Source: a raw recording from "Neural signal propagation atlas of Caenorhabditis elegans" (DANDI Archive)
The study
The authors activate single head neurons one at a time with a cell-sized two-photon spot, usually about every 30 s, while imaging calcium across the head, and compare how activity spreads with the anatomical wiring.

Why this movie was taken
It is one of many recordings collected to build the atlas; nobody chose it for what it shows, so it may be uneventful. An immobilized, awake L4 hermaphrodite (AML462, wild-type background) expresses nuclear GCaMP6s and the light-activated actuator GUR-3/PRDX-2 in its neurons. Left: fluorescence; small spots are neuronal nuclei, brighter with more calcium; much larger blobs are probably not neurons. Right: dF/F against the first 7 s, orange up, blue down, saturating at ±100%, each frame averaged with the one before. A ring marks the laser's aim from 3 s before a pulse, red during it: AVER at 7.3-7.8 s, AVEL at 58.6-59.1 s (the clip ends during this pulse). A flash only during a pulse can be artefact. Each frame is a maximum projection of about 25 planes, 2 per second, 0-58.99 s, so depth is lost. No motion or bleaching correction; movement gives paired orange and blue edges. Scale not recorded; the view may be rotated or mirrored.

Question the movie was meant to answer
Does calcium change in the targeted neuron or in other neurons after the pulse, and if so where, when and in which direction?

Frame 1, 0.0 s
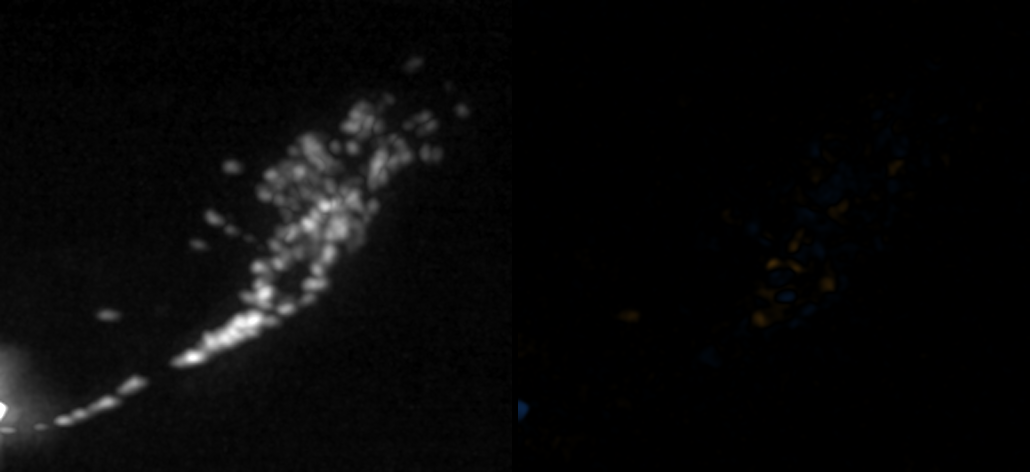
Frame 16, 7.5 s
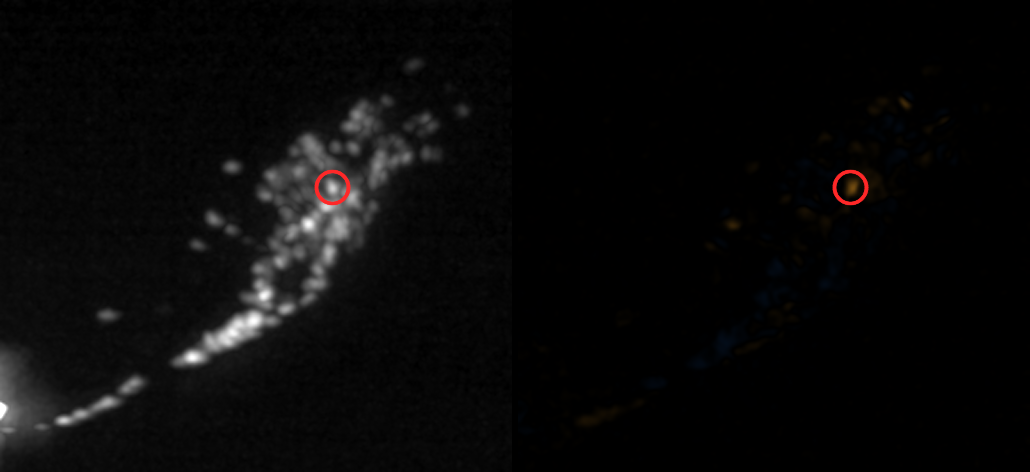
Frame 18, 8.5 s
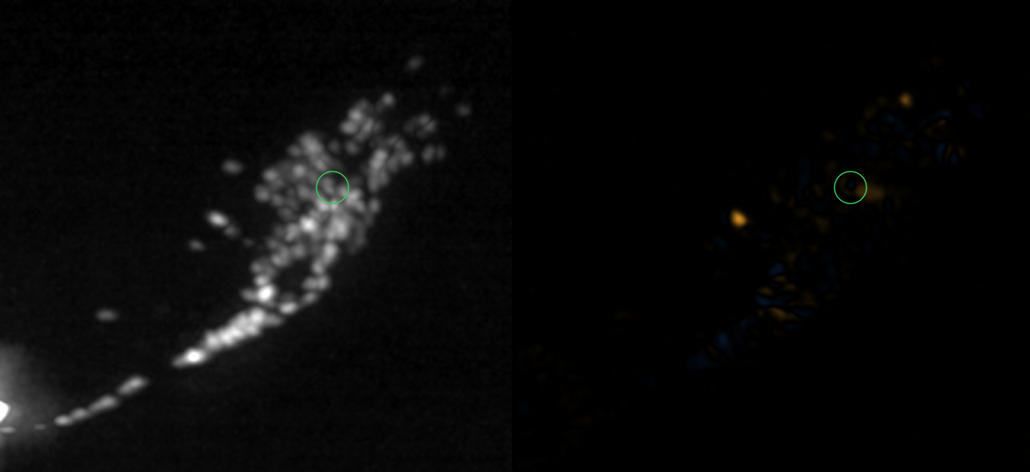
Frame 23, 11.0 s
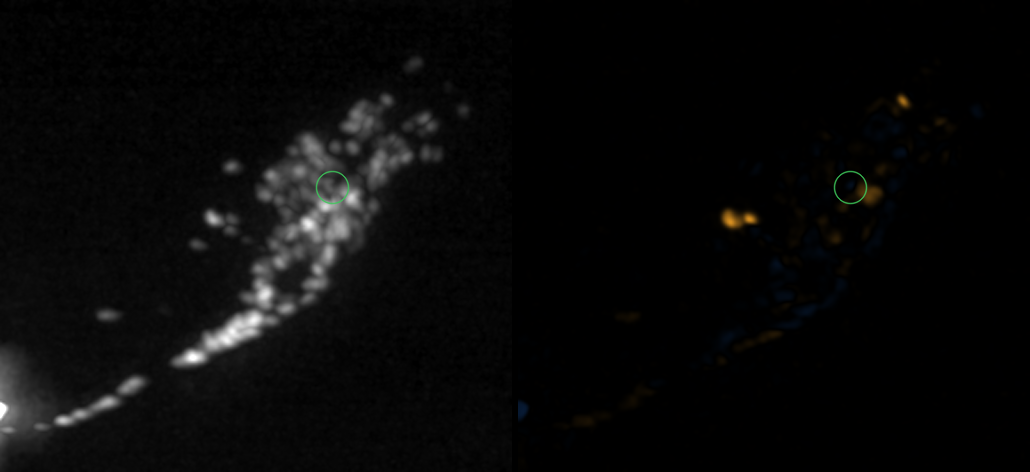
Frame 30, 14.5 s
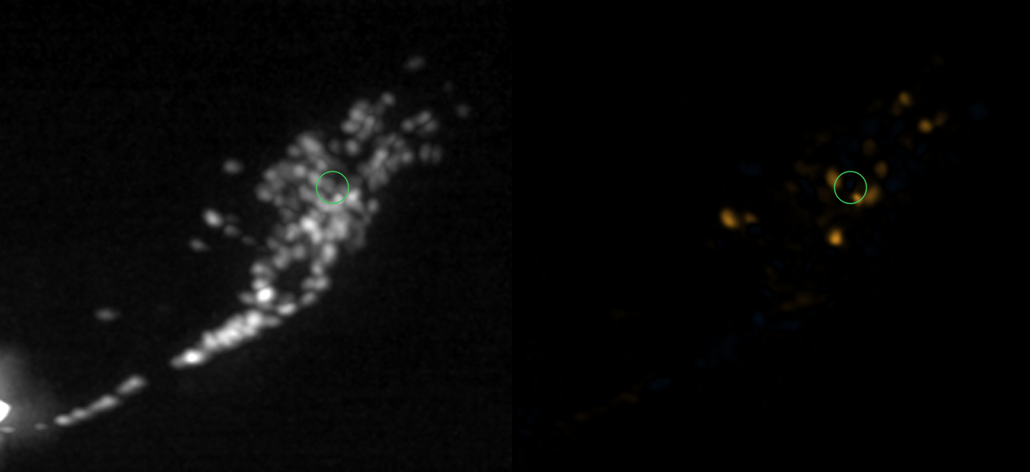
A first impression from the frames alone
The strongest apparent follower of AVER may already be brightening before the pulse. The dF/F view at 6.5 s, about 0.8 s before the laser, shows faint compact gain at or next to the isolated posterior neuron. A second faint spot lies close to its companion, and the gain is still there at 7.5-8.0 s before the clear jump at 8.5 s. My notes dated this response to 8.5 s and flagged only the small anterior nucleus as early. If both cells began before the laser, the largest post-pulse responses belong to an ongoing event that AVER's pulse happened to meet. Caution: the same cell was faintly dim at 5.0 s, the companion's early spot is slightly offset, and edges appear in the posterior ganglia at 6.5 s, so displacement may supply the early signal.

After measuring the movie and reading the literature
Early glow before laser is mostly tissue jerk
The faint brightening of an isolated neuron just before the laser comes mostly with a sideways twitch of the tissue, but because that neuron and a small front cell later brighten together with no laser pulse, their large change after this one pulse cannot safely be called a response to it.

The decisive test, motion-corrected 3D traces with the second colour channel, cannot be run: only depth projections are available. A projection turns tilt or twitch into apparent brightness, and averaging of successive frames in the dF/F view spreads a one-frame event; I measured the unaveraged left panel.

The pixels do show a gain at 6.5 s. In frame 14, before the 7.3 s pulse, the isolated nucleus A is 43% above baseline and its companion B 40%, more than frame noise. In that frame only, the posterior row jumps 2.7 px while the rest of the head stays still, and a neighbour, D, dims by 46%. Next frame B and D are back. The companion that lights up later is another nucleus.

Movement explains most of this, though not cleanly. Over 105 other frames A brightens with its own sideways shift (rho 0.67), and does so in 3 of 4 frames with a large shift; at 51.5 s the same pattern, A and B up and D down, recurs. Against this, the shift of the whole posterior patch does not predict A's brightness, A dims in the largest other jerk, and its gain at 6.5 s is larger than in those four frames.

After the twitch A sits 20-30% up until 8.0 s, within its noise: 11% of quiet windows do as much, and without the displaced frames no onset is significant (p=0.35). Early calcium in A is not excluded. A and F are the only 2 of 53 nuclei with an early gain and the only 2 with a large later rise; over six movies 4 of 4 large risers had gained early. The small anterior nucleus F is better supported as early (p=0.003-0.011 without displaced frames), but only p=0.03-0.05 on frames wholly before the pulse.

The reader's larger worry gets support from later in the clip. A and F rise together once more from about 40-45 s to roughly +200% with no new pulse, correlating at 0.90, and A makes jumps as large as that at 8.5 s. So the pair can be active without a fresh pulse. Against pure coincidence, F's jump at 8.5 s is unmatched and falls in the same frame as A's. A pulse that triggered or amplified a ready event fits equally. The ring shows a flash then baseline, while a nucleus to its right rises; whether AVER was activated is unclear.

Only 1 of 5 other movies (SMDDL) had large risers; both had begun before the pulse. The source paper already guards against these problems with 3D tracking, an autoresponse criterion and unstimulated nulls. The early glow is chiefly movement; the causal caution is ordinary for one trial.

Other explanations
Rival 1: AVER's pulse drives A and F from a flat baseline. For: sharp simultaneous step at f18; a nucleus just right of the ring rises from f17 to +65% and could be the activated AVER or AVAR. Against: F is early; A and F rise again without a new pulse; the pixels under the ring return to baseline after the flash (+140% f16, -9% f17), so no autoresponse is evident there. About 30%.
Rival 2: A truly began calcium entry at 6.5 s. For: A and F are the only 2 of 53 nuclei gaining early and the only 2 large later; over all 6 movies 4 of 4 large post-pulse risers had gained >=25% early (7 early nuclei in all); A's f14 gain exceeds that in other shifted frames. Against: p=0.35 without displaced frames; the shared factor could be movement. About 25%.
Rival 3: the whole 8.5 s step is movement. Against: A stays above +100% for several frames after the patch shift ends. About 3%.
Rival 4: laser light. Against: f14 ends before the pulse. About 1%.
Rivals 1 and 2 answer different questions and overlap with the best explanation.

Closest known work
Nearest, opened: PMC10632145, the source paper. Same data set; already treats movement, unstimulated transients and trial variability as general problems. What is left as new is only the description of this one trial. PMC11228852 (TWISP; opened by passages): same strain and method; no pre-pulse onset in the passages read. PMC4791602 (opened by passages): pharyngeal pumping; relevant only if the twitch is pharyngeal, which is untested. PMC5436637 (not opened, abstract only): automated 3D neuron tracking in a deforming worm brain.

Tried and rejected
Whole-head drift: rejected, head patch shifts about 0 px. Saturation: none in A. First tracker let B hop onto A at f18; replaced by a position-capped one. Wide-window and brightest-pixel measures of A gave the same null as the tracked aperture. Order of A and F in the second rise: no clear lag peak. Posterior patch shift as a predictor of A's brightness: failed (rho 0.11). The AVEL movie's displacement-brightness relation was not used, because tracking is poor there. Earlier 27%-versus-8% comparison of isolated nuclei rests on 3 displaced samples and is superseded by a check. Identities of A, N and F were not established.

